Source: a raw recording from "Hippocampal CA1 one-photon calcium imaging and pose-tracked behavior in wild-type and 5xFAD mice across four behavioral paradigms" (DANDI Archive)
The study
The collection covers wild-type and 5xFAD (Alzheimer's model) mice in three open-field paradigms and a contextual fear task, some given saline or the NMDA-receptor antagonist MK-801. It was made for asking how CA1 cells represent place, movement, objects and context across days, genotypes and treatments.

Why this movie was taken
It is one recording of many, not chosen for what it shows. A freely moving 12-month-old female 5xFAD mouse is back in a chamber explored 14 days earlier, where 7 days earlier it got a footshock followed by saline. No shock or injection today. GCaMP6s (AAV, CAG promoter) brightens as calcium rises in active neurons, seen through a GRIN lens. Left: fluorescence, fixed contrast. Right: local dF/F above each pixel's 30th percentile, diffuse background removed, black 0 to white +149.9%; field-wide changes show only on the left. 178 frames, each averaging 10 raw frames, about 0.34 s apart, 0-59.43 s, starting 68 s into the session; fast events are blurred. Pixels 2.5 µm; rigid motion correction; possibly rotated or mirrored. The animal is not shown; the authors' scoring lists no freezing bouts of 1 s or more, and body motion index is highest at about 26-30 s.

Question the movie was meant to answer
Which CA1 cells show calcium activity during re-exposure to the chamber, when, and does it relate to the animal's movement?

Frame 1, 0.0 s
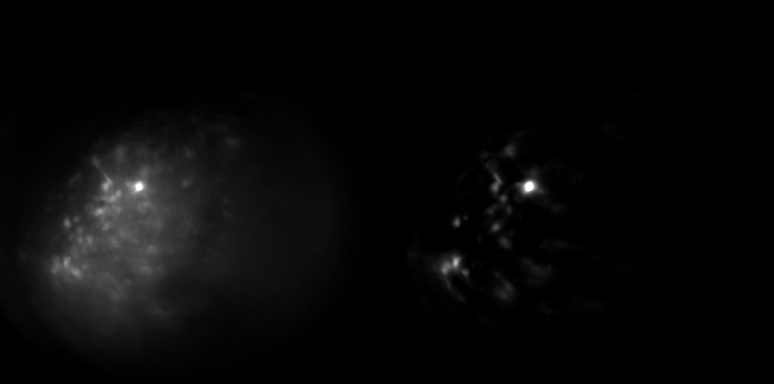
CA1 pyramidal neurons, packed in a thin layer beneath the GRIN lens, fire sparsely. Inputs from CA3 and entorhinal cortex carry information about place and context, and in other recordings small subsets fire complex-spike bursts at particular locations while most cells stay quiet. Each burst opens voltage-gated calcium channels, and GCaMP6s reports the calcium rise, then fades over a second or more, so brightness lags and outlasts spiking. The CAG promoter is not restricted to pyramidal cells, so some signals could come from interneurons or even glia. This 5xFAD mouse carries amyloid pathology, which in other studies leaves some neurons hyperactive and others silent; the test here is which cells become active in the once-shocked chamber, and whether they follow movement.

At this moment a minority of cells is active. One soma is far above its own baseline, saturating the dF/F scale, probably after a strong burst. A cluster of neighbours at the edge of the labelled region is moderately elevated, with faint strands running from it that are probably dendrites, and a thin, straight process elsewhere also carries signal. Many other labelled somata sit near baseline. The far half of the field shows almost no cells, so its silence may reflect poor expression or focus. One frame cannot tie any of this to behaviour.

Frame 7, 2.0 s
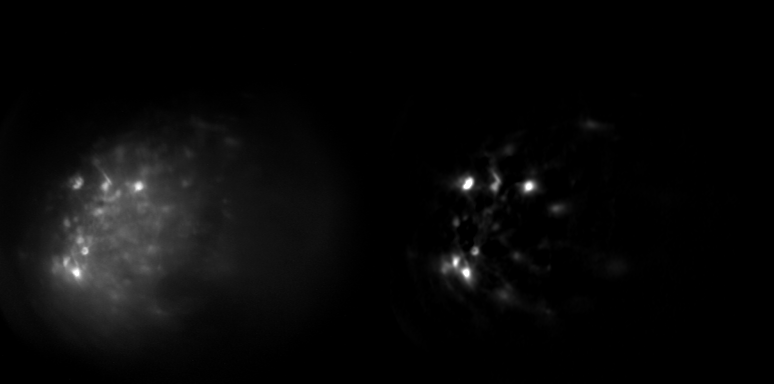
CA1 cells are being recruited one after another rather than together, as expected if each pyramidal neuron crosses its own burst threshold when its particular inputs converge. A soma at the border of the labelled region, near baseline at first, begins to rise by 0.7 s and saturates the dF/F scale by about 1.3 s; that climb probably reflects repeated spikes or bursts summing in slow GCaMP6s. One member of the edge cluster climbs more gradually through 2.0 s, while its neighbour changes less. A further cell appears only at about 1.7 s, as a ring: calcium-bound sensor fills its cytoplasm and is probably largely excluded from the nucleus.

The first bright soma is slowly dimming, consistent with calcium clearance and indicator decay after its burst. The straight process and the soma at its base brighten together at 2.0 s, suggesting they belong to one neuron. Staggered onsets argue against a shared motion artefact, but cannot show whether place, context or movement drives these cells.

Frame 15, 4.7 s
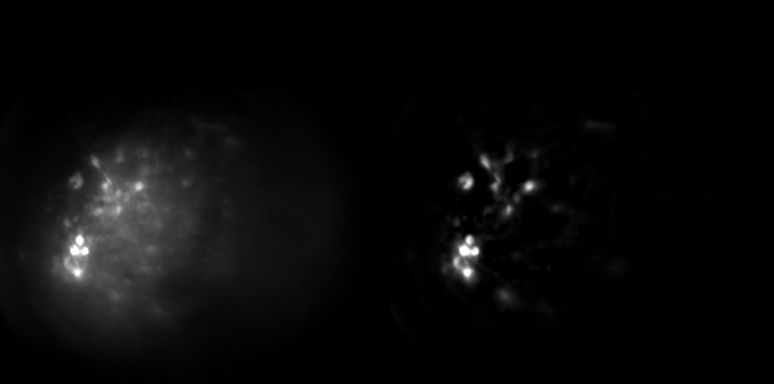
Three touching somata beside the edge cluster are recruited within about a second. The ring-shaped cell brightens first, its upper neighbour appears at 2.4 s, and the third is bright by 3.0 s and above the display range by 3.4 s, as if bursts add calcium faster than it is cleared. Shared input is a plausible cause. Scattered light can mix neighbours in one-photon imaging, but their separate outlines and staggered onsets argue for distinct cells. Hyperactive clusters near plaques are known from other amyloid mice, but nothing here marks plaques.

Meanwhile the border body changes shape because a second part of it switches on: its compact lobe is already dimming when the opposite side nearly doubles between 2.0 and 2.7 s. At roughly twice a soma's width, it is probably two or more touching cells firing in turn rather than one soma whose dark nucleus reappears.

Between 4.0 and 4.7 s a soma-like body lights up at the far end of the straight process, and a spot over 100 µm away beyond its base rises in the same frames, while the base barely changes. Coincident input fits. This weakens my earlier assignment of the process to the base soma. The first recruitment fell in a quiet spell and the second in moderate movement, so neither needed the animal's strongest movement.

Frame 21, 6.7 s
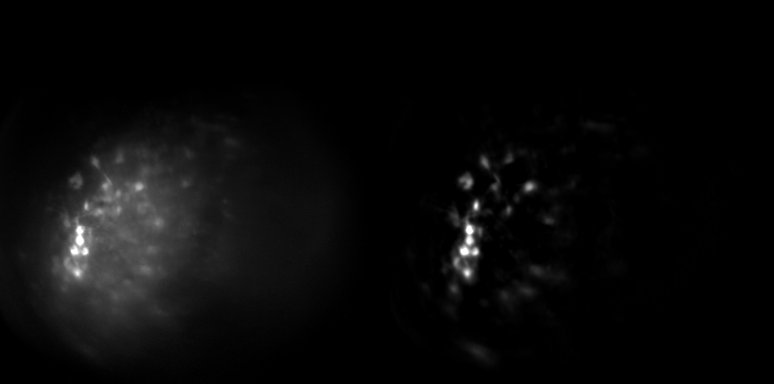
Recruitment now extends to the cells above the active triplet, while the triplet itself stays high. A small, compact body some distance above it switches on at 5.4 s and peaks at about 5.7-6.0 s. A soma touching the triplet's upper member is barely visible at 5.7 s, then climbs to saturation by 6.7 s, probably through repeated bursts. Because the farther body lit before the nearer soma, a simple calcium wave creeping outward from the triplet is unlikely; overlapping synaptic input arriving at different times fits better. Thin strands beside the new soma also gain signal and could be its dendrites.

The triplet's upper member, which had been dimming to 5.0 s, rebrightens at 5.4 s in step with the compact body, suggesting a second burst, although light from the soma above may add to it and display saturation hides its neighbours' changes. The first bright soma and the lower edge-cluster soma dim as calcium clears. Blurred patches brightening below are probably out-of-focus cells or neuropil. Movement is moderate at 4-6 s and low at 6-8 s, so the soma's climb does not track it.

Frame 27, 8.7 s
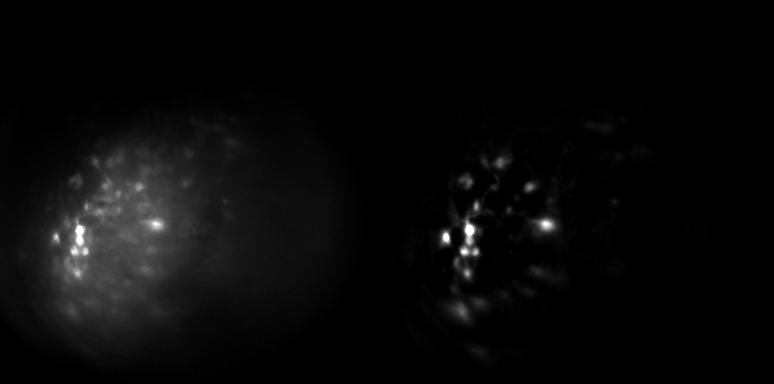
CA1 activity is now passing to cells outside the active column. Two somata about ten soma widths apart (some 250 µm), on opposite sides of it, ramp up almost together. The outer one emerges at 7.1 s and is near saturation by 8.1 s. The inner one, faint at 6.7 s, climbs more gradually to 8.7 s, and a tapering extension pointing back toward the column is probably a proximal dendrite. Their similar timing across quiet tissue suggests shared or coincident synaptic input rather than contact between neighbours, though one coincidence cannot establish that they are co-tuned.

Meanwhile the triplet and the compact body above it dim, so their firing has probably slowed enough for calcium clearance to win. The soma touching the triplet's top stays above the display range, but the light at its rim stops rising at about 8 s, so its own firing may already be easing. From about 8.1 s a blurred patch below the edge cluster brightens, probably out-of-focus cells, and by 8.4 s a body near the straight process's far end does too. This staggered turnover would fit cells tuned to successive places or moments, but position is not shown.

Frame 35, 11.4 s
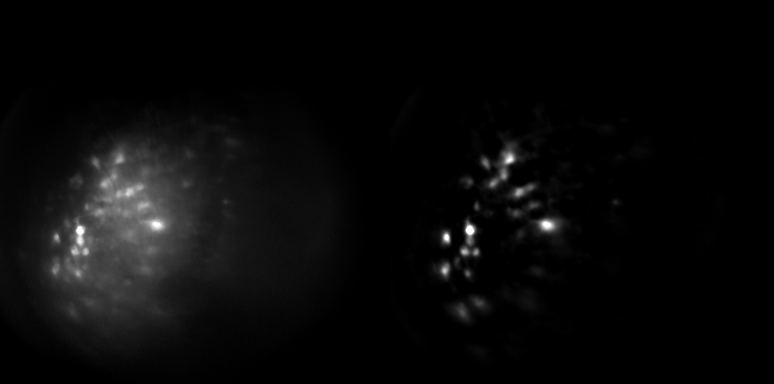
CA1 now recruits a local group almost together, in contrast to the one-by-one recruitment described earlier. Until 10.4 s turnover stays staggered: a soma outside the edge cluster emerges at 9.7 s and stays bright, and a small body between the column and the inner soma follows at about 10.1 s. Then, between 10.4 and 11.1 s, several somata in the upper labelled region rise, and by 11.4 s about six to eight are clearly elevated. The inner soma, which had been dimming, brightens again with them, probably from a new burst.

Such near-synchrony suggests a shared excitatory drive, perhaps a CA3 population burst or a change in position or behaviour; no field potential or position trace is shown to decide. Diffuse fluorescence around the group also rises, consistent with neuropil or out-of-focus cells joining. The triplet keeps fading and the edge cells do not jump, so a field-wide focus shift is an unlikely cause. The event precedes the strongest movement.

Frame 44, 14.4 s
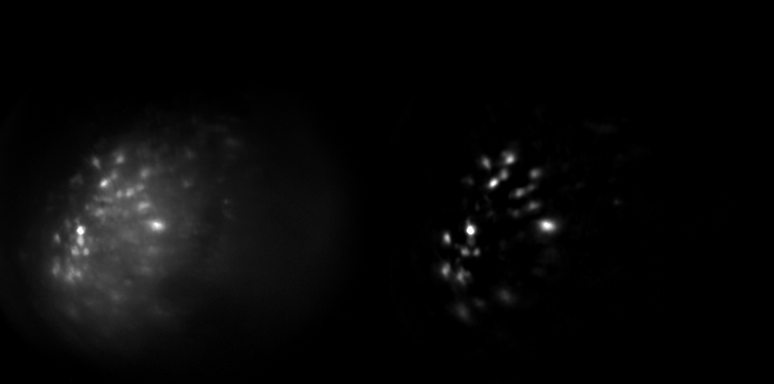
The upper CA1 group passes its peak and decays, while individual members still add bursts of their own. One soma in the group jumps from moderate to very bright between 11.4 and 12.1 s, within about a frame of its neighbours, and holds before dimming from about 13 s. A neighbour across the group is the real laggard: barely visible at 11.4 s, it peaks near 12.8 s and stays moderately bright. The other members crest near 12.1 s and fade together with the diffuse glow around them, as expected if a brief shared drive ended and calcium is being cleared from somata and neuropil. The laggard suggests that the drive was shared but each cell's burst was its own.

The inner soma and the one atop the triplet remain very bright, the latter for almost eight seconds. Both exceed the display range, and the rim of the soma atop the triplet has been fading since about 8 s, so slow clearance after a very large calcium load explains it as well as sustained firing. Activity then shifts to the lower region: a blurred patch, probably out-of-focus cells, appears by 13.4 s, and somata in the edge cluster begin rising at about 14.1 s. The peak movement period is still ahead.

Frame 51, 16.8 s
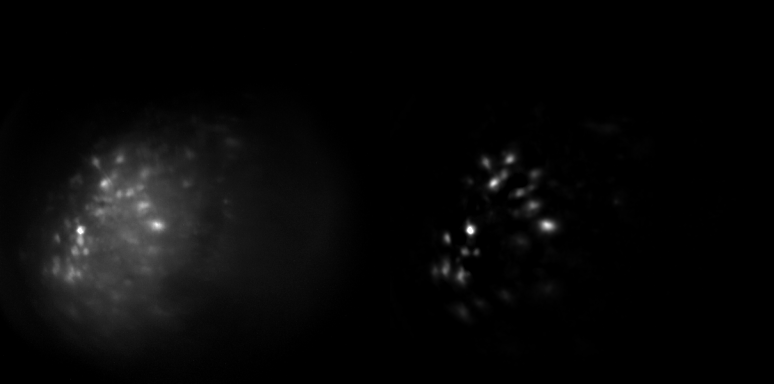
CA1 is mostly in a decay phase, with calcium clearing slowly and only a few cells adding activity. The upper group stays visible more than five seconds after its shared onset and the soma outside the edge cluster dims, so most of this light is probably lingering calcium and slow indicator rather than new spiking: single bursts in this field typically fade with a time constant of about 4-5 s. A new soma at the outer side of the edge cluster switches on between 15.4 and 16.1 s, while its neighbours change little after a small rise in the lower one by about 15 s. That single recruitment again points to cell-specific input.

The soma atop the triplet has been above the display range for about ten seconds, but its unsaturated rim has dimmed throughout. A strong early burst clearing roughly twice as slowly as usual would look like this, so continued firing is possible but not shown.

At 16.8 s the sharp riser of the upper group rebrightens with a broader outline, the member nearest the inner soma is brighter, and a diffuse patch appears in tissue below them. Background fluorescence rises too, so another shared drive may be starting, but one frame cannot establish it.

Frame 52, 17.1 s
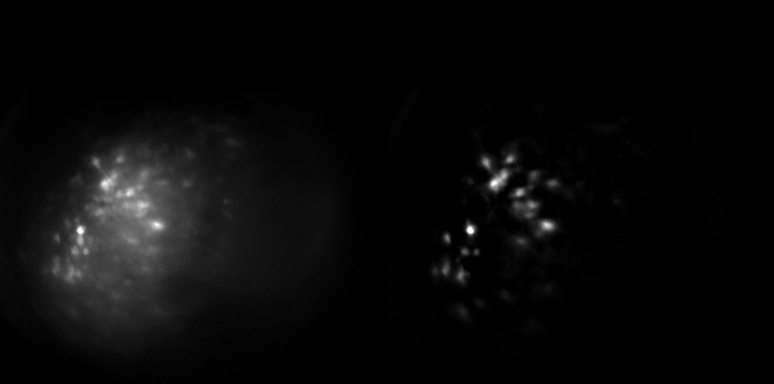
A second shared drive does seem to be reaching the upper CA1 group, supporting the tentative reading at 16.8 s. Within a third of a second, the large soma at the base of the straight process appears broader, a body beside it lights up, a mid-group soma brightens sharply, and dim neighbours near the inner soma emerge. The surrounding diffuse glow rises with them, probably from neuropil and out-of-focus cells receiving the same excitation. The triplet and edge cluster barely change and the inner soma does not jump, so this looks regional rather than a field-wide brightness or focus change. Coming about six seconds after the first group event, it could reflect recurrent input to overlapping cells. Both group events arrive while the body motion index is fairly low, so vigorous movement is an unlikely trigger.

The straight process now resolves into fine parallel lines against the brighter glow, so it may be several fibres, or even an optical feature, rather than one neurite; its earlier use to link somata is doubtful.

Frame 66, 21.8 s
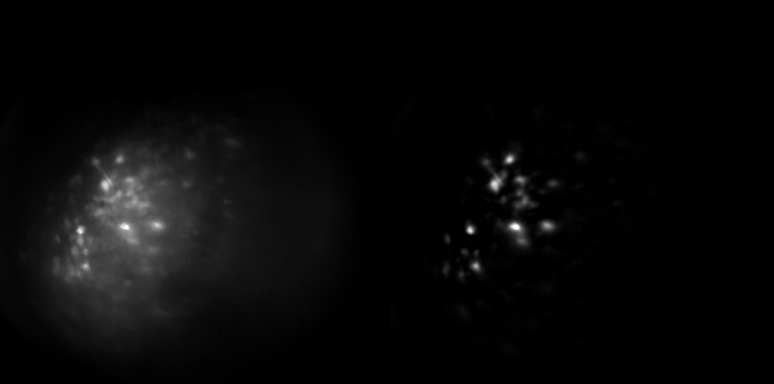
The upper CA1 group carries the second shared drive to a crest at about 18-19 s, then slowly clears calcium, while other cells add their own bursts. The soma beyond the process's far end jumps by 17.8 s, and the base soma and mid-group cells are brighter by 18.8 s; most then fade together with the diffuse glow. The far-end body dims while the base soma brightens, further evidence that they are separate cells.

Between 17.8 and 18.8 s a soma beside the edge cluster switches on, with a faint tapering strand that is probably a proximal dendrite, then decays. After 20.1 s, as the group fades, a soma between the column and the inner soma climbs to saturation by 21.8 s, and the blurred patch below it brightens earlier and less. This late burst suggests input separate from the group's drive.

The soma atop the triplet drops back into the display range at about 19 s and keeps fading smoothly, completing a decay already visible at its rim. The group crests while the animal barely moves: the body motion index at 18-20 s is lower than in any earlier window, so this event needs no vigorous movement.

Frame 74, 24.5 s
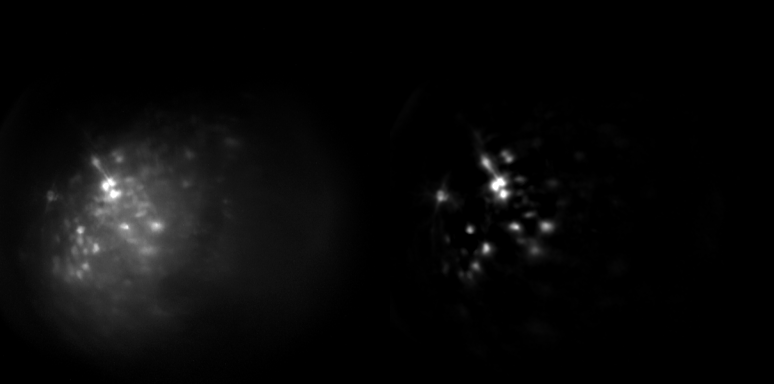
CA1 activity now concentrates in a tight knot at the base of the straight process while the rest of the upper group keeps clearing calcium. The body at the process's far end brightens first, between 21.8 and 22.2 s. The base soma, the neighbour touching it and another body just below then begin rising within the same frame, at about 22.8 s, but reach the top of the display range one after another by about 24.5 s. Near-simultaneous onset suggests strong local shared input with bursts of different strength, though scattered light may exaggerate the overlap.

The straight process brightens alongside them, and its signal extends past the far-end swelling by 24.2 s. This partly revives the neurite reading, probably a dendrite or small bundle, although its owner is unclear.

Around 24.2 s a previously dark cell at the outer margin lights up with radiating strands, as does a soma beside the edge cluster. The radiating cell could be an interneuron or a dendrite-filled pyramidal cell; its quick onset makes an astrocyte less likely but not excluded. The knot's rise coincides with movement building up, from a low index at 20-22 s to well above it by 24-26 s, so a link is possible, but one coincidence cannot establish it.

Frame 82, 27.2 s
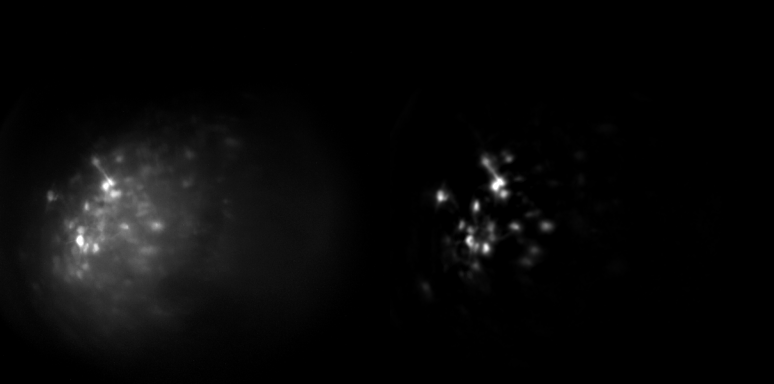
A new local group of CA1 cells switches on in and around the earlier active column, the first recruitment here to coincide with the start of the strongest movement. A ring-shaped soma is faint at 26.2 s, clear by 26.9 s and very bright at 27.2 s. A compact body above it rises on the same schedule, and several neighbours join as the diffuse glow around them increases. Shared excitatory input during movement would fit, but so would a new location, and one coincidence cannot separate them. The radiating cell keeps dimming and the tissue hardly shifts, which argues against a field-wide motion artefact, although small local movement could contribute to the ring-like rims.

Before this, cells were mostly firing independently: the radiating cell and the soma beside the edge cluster brighten to about 25.5 s and then dim slowly, as does the knot. But as the new group lights up, the knot's base soma fires again, rebrightening by about a fifth between 26.5 and 27.2 s, and its touching neighbour gains a little, while the body below them goes on fading. The drive that arrives with strong movement therefore reaches beyond the column to part of the knot, and selects among neighbours within it.

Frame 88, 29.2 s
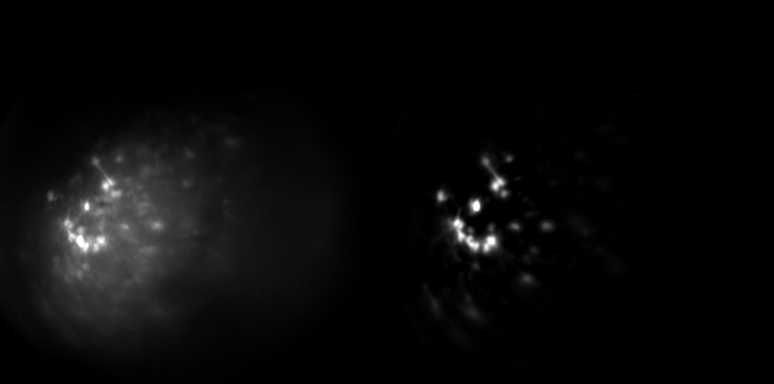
The CA1 group that switched on as strong movement began keeps recruiting members, one after another, within the movement peak. The compact body above the ring-shaped soma saturates by 27.9 s, as do cells touching the ring, probably from repeated bursts. A soma on the group's inner side then emerges at about 28.2 s and saturates by 29.2 s. On the outer side, a body with fine radiating strands rises from 27.9 to 28.5 s, and the cell between it and the ring follows, filling in an arc of active somata. Because the far body precedes the one between, calcium is unlikely to be spreading by contact; staggered bursts under shared input fit better. The strands are probably dendrites, though a glial contribution is possible.

Streaky patches in the lower tissue brighten from 28.2 s, perhaps out-of-focus processes or neuropil. Meanwhile the knot and the earlier radiating cell fade, so any movement-related drive reaches only some cells, and location remains an alternative.

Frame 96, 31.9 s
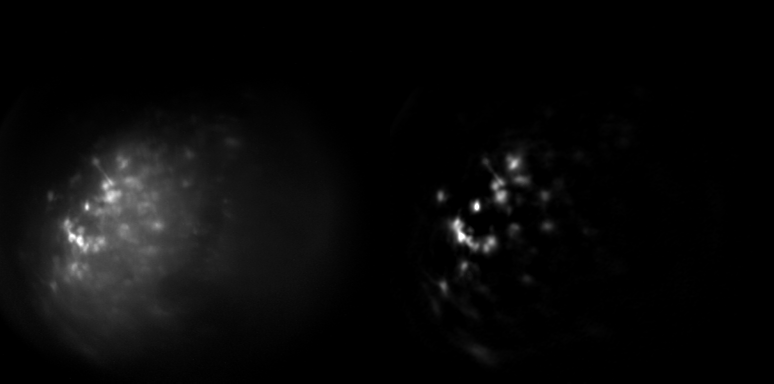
The CA1 arc recruited during strong movement is now mostly clearing calcium, and a third near-synchronous drive begins just after that movement window. From 29.5 s the soma on the arc's inner side dims and its neighbours fade more slowly, while the compact body stays very bright, at the limit of the display. Within the knot, a soma below the base cell rises between 30.2 and 30.6 s and holds, a separate burst while its neighbours decline.

Between 30.9 and 31.9 s, a cell beside the straight process's far end climbs steeply, another lights below it, and two bodies in the lower labelled region emerge. Diffuse fluorescence rises with them, and unlike in the two earlier events not only in the upper tissue but also in the lower labelled region, probably neuropil and out-of-focus cells. The arc's own fluorescence keeps falling, so a change in illumination is unlikely. Shared but weaker excitation spread over a wider area fits best. The cell beside the far end lies next to, and is distinct from, the one that fired in the earlier events, and several of their brightest members stay dim, so this is a different mix of cells. With all three such events outside the strongest movement, peak movement is not needed to trigger them, although a change in behaviour or place could.

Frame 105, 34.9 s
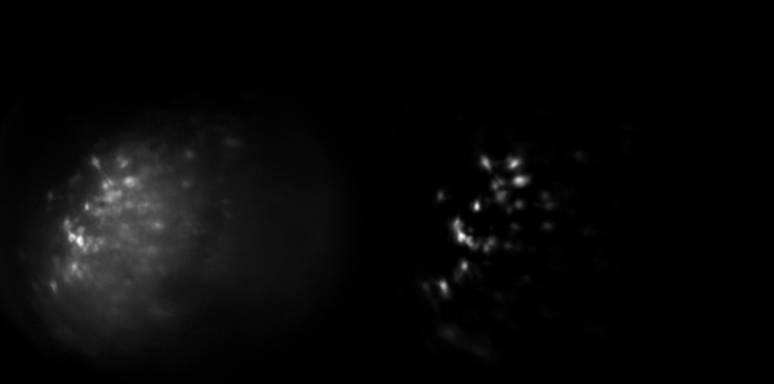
The third shared drive crests in CA1 at about 32-33 s, then gives way to calcium clearance and one fresh burst. The cell beside the straight process's far end is near its peak by 32.2 s, while the soma below it lags, climbing from dim at 31.9 s to saturation by 32.9 s; a mid-group soma emerges with it. The two lower bodies also strengthen to about 33 s and hold. Diffuse upper fluorescence recedes sooner than these somata, consistent with brief shared excitation followed by cell-specific bursts and slow GCaMP6s decay.

The far-end body then switches on at 34.2 s and is bright by 34.9 s as its neighbours fade. It tapers into the process, so it is probably a soma with a proximal dendrite, though the process's base does not brighten with it. The arc and its compact body keep dimming, so their firing has probably slowed. This new recruitment falls well after peak movement, so strong movement is not required for it.

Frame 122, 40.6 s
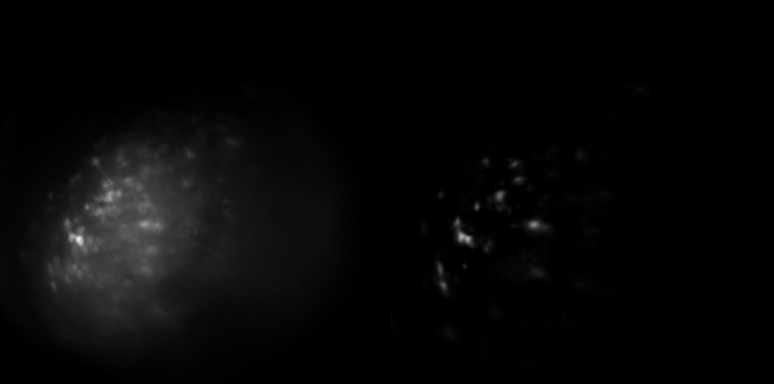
CA1 first clears calcium from the third shared drive, then recruits a few separate cells. The far-end body and its neighbours dim after their bursts, with slow GCaMP6s prolonging the light.

Between 36.3 and 37.6 s a small coincident event interrupts this decline: the far-end body and a spot beyond the process's base rise in the same frames, and a soma in the knot and one farther inward follow within about half a second. The same far-end body and spot also lit together early in the recording, so they may share input, while most of the upper group keeps fading. Between 37.9 and 38.9 s two arc somata, one on the inner side of its brightest member and one at its outer end, rebrighten as well, which could reflect renewed spiking.

Between 38.6 and 39.6 s, three distant sites rise together: an inner soma with a blurred tail, a diffuse patch below it, and an elongated body above the fading lower edge soma. Coincident input could explain this, and the blur suggests out-of-focus cells or neuropil; tissue displacement is well under 1 µm, too small to produce it. The upper group does not join. Movement has picked up again by then, though less than at its earlier peak, so a link is possible but rests on few cells.

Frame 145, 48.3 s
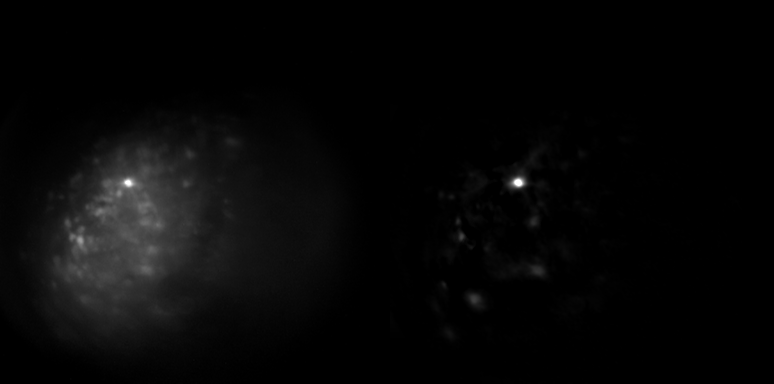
CA1 has largely gone quiet, and one neuron then fires strongly on its own. From 40.6 to 45.7 s the knot, most of the arc and the lower edge cells dim, so calcium clearance outweighs new spiking; only the arc's lower tip fires afresh, at 43.0-43.6 s. The inner soma bursts a second time, cresting near 42 s, fades, then by 45.7 s shows a rounder shape with signal above it, perhaps a neighbouring cell taking over.

By 43.3 s several blurred patches appear along the lower margin. Most stay weak, but one climbs to about 45 s and decays slowly, as an out-of-focus active cell would; the tissue shifts by less than 1 µm, so displacement is an unlikely cause.

In the upper group a soma emerges by 47.0 s and saturates by about 47.7 s, becoming the brightest cell in raw fluorescence too. It lies at or just beside a body that had been fading. This steep climb probably reflects repeated bursts; its neighbours do not follow, so cell-specific input fits better than a fourth shared drive. Movement is moderate, well below its earlier peak, and similar movement a few seconds before recruited few cells, so movement alone does not explain this burst.

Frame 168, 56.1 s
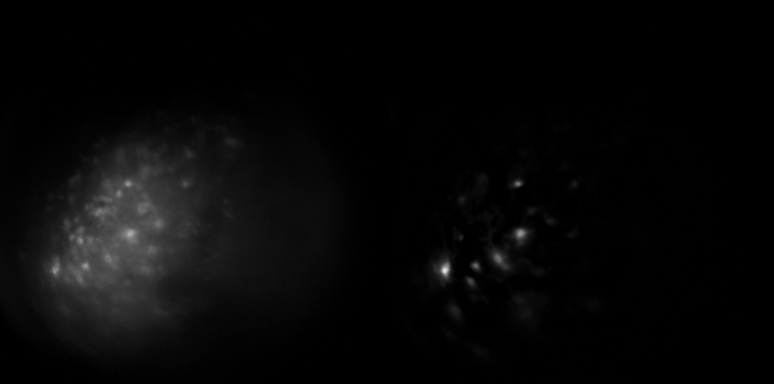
CA1 shifts from one dominant cell to a series of bursts across the lower labelled region. The upper soma drops below the display ceiling at about 51 s and fades steadily but is still visible at 56.1 s, so its firing has probably largely stopped while calcium clears and slow GCaMP6s prolongs the light. An inner soma brightens modestly by 50.7 s. A lower soma with a tapering, probably dendritic extension follows at 51.4-51.7 s, and its close neighbour by 54.7 s, as the first cell dims. This staggered order suggests separately timed bursts.

By 56.1 s three well-separated somata are bright: one at the outer margin, with faint strands that may be dendrites, and two on the inner side. All three rise within about 1.4 s while the earlier pair and the upper soma dim, so coincident or shared input fits better than field-wide brightening. The body motion index surges again at 52-54 s, yet almost no cell is recruited in that window; the trio rises after it has subsided. A delayed effect, place or context could contribute, but a direct drive by movement is not supported here.

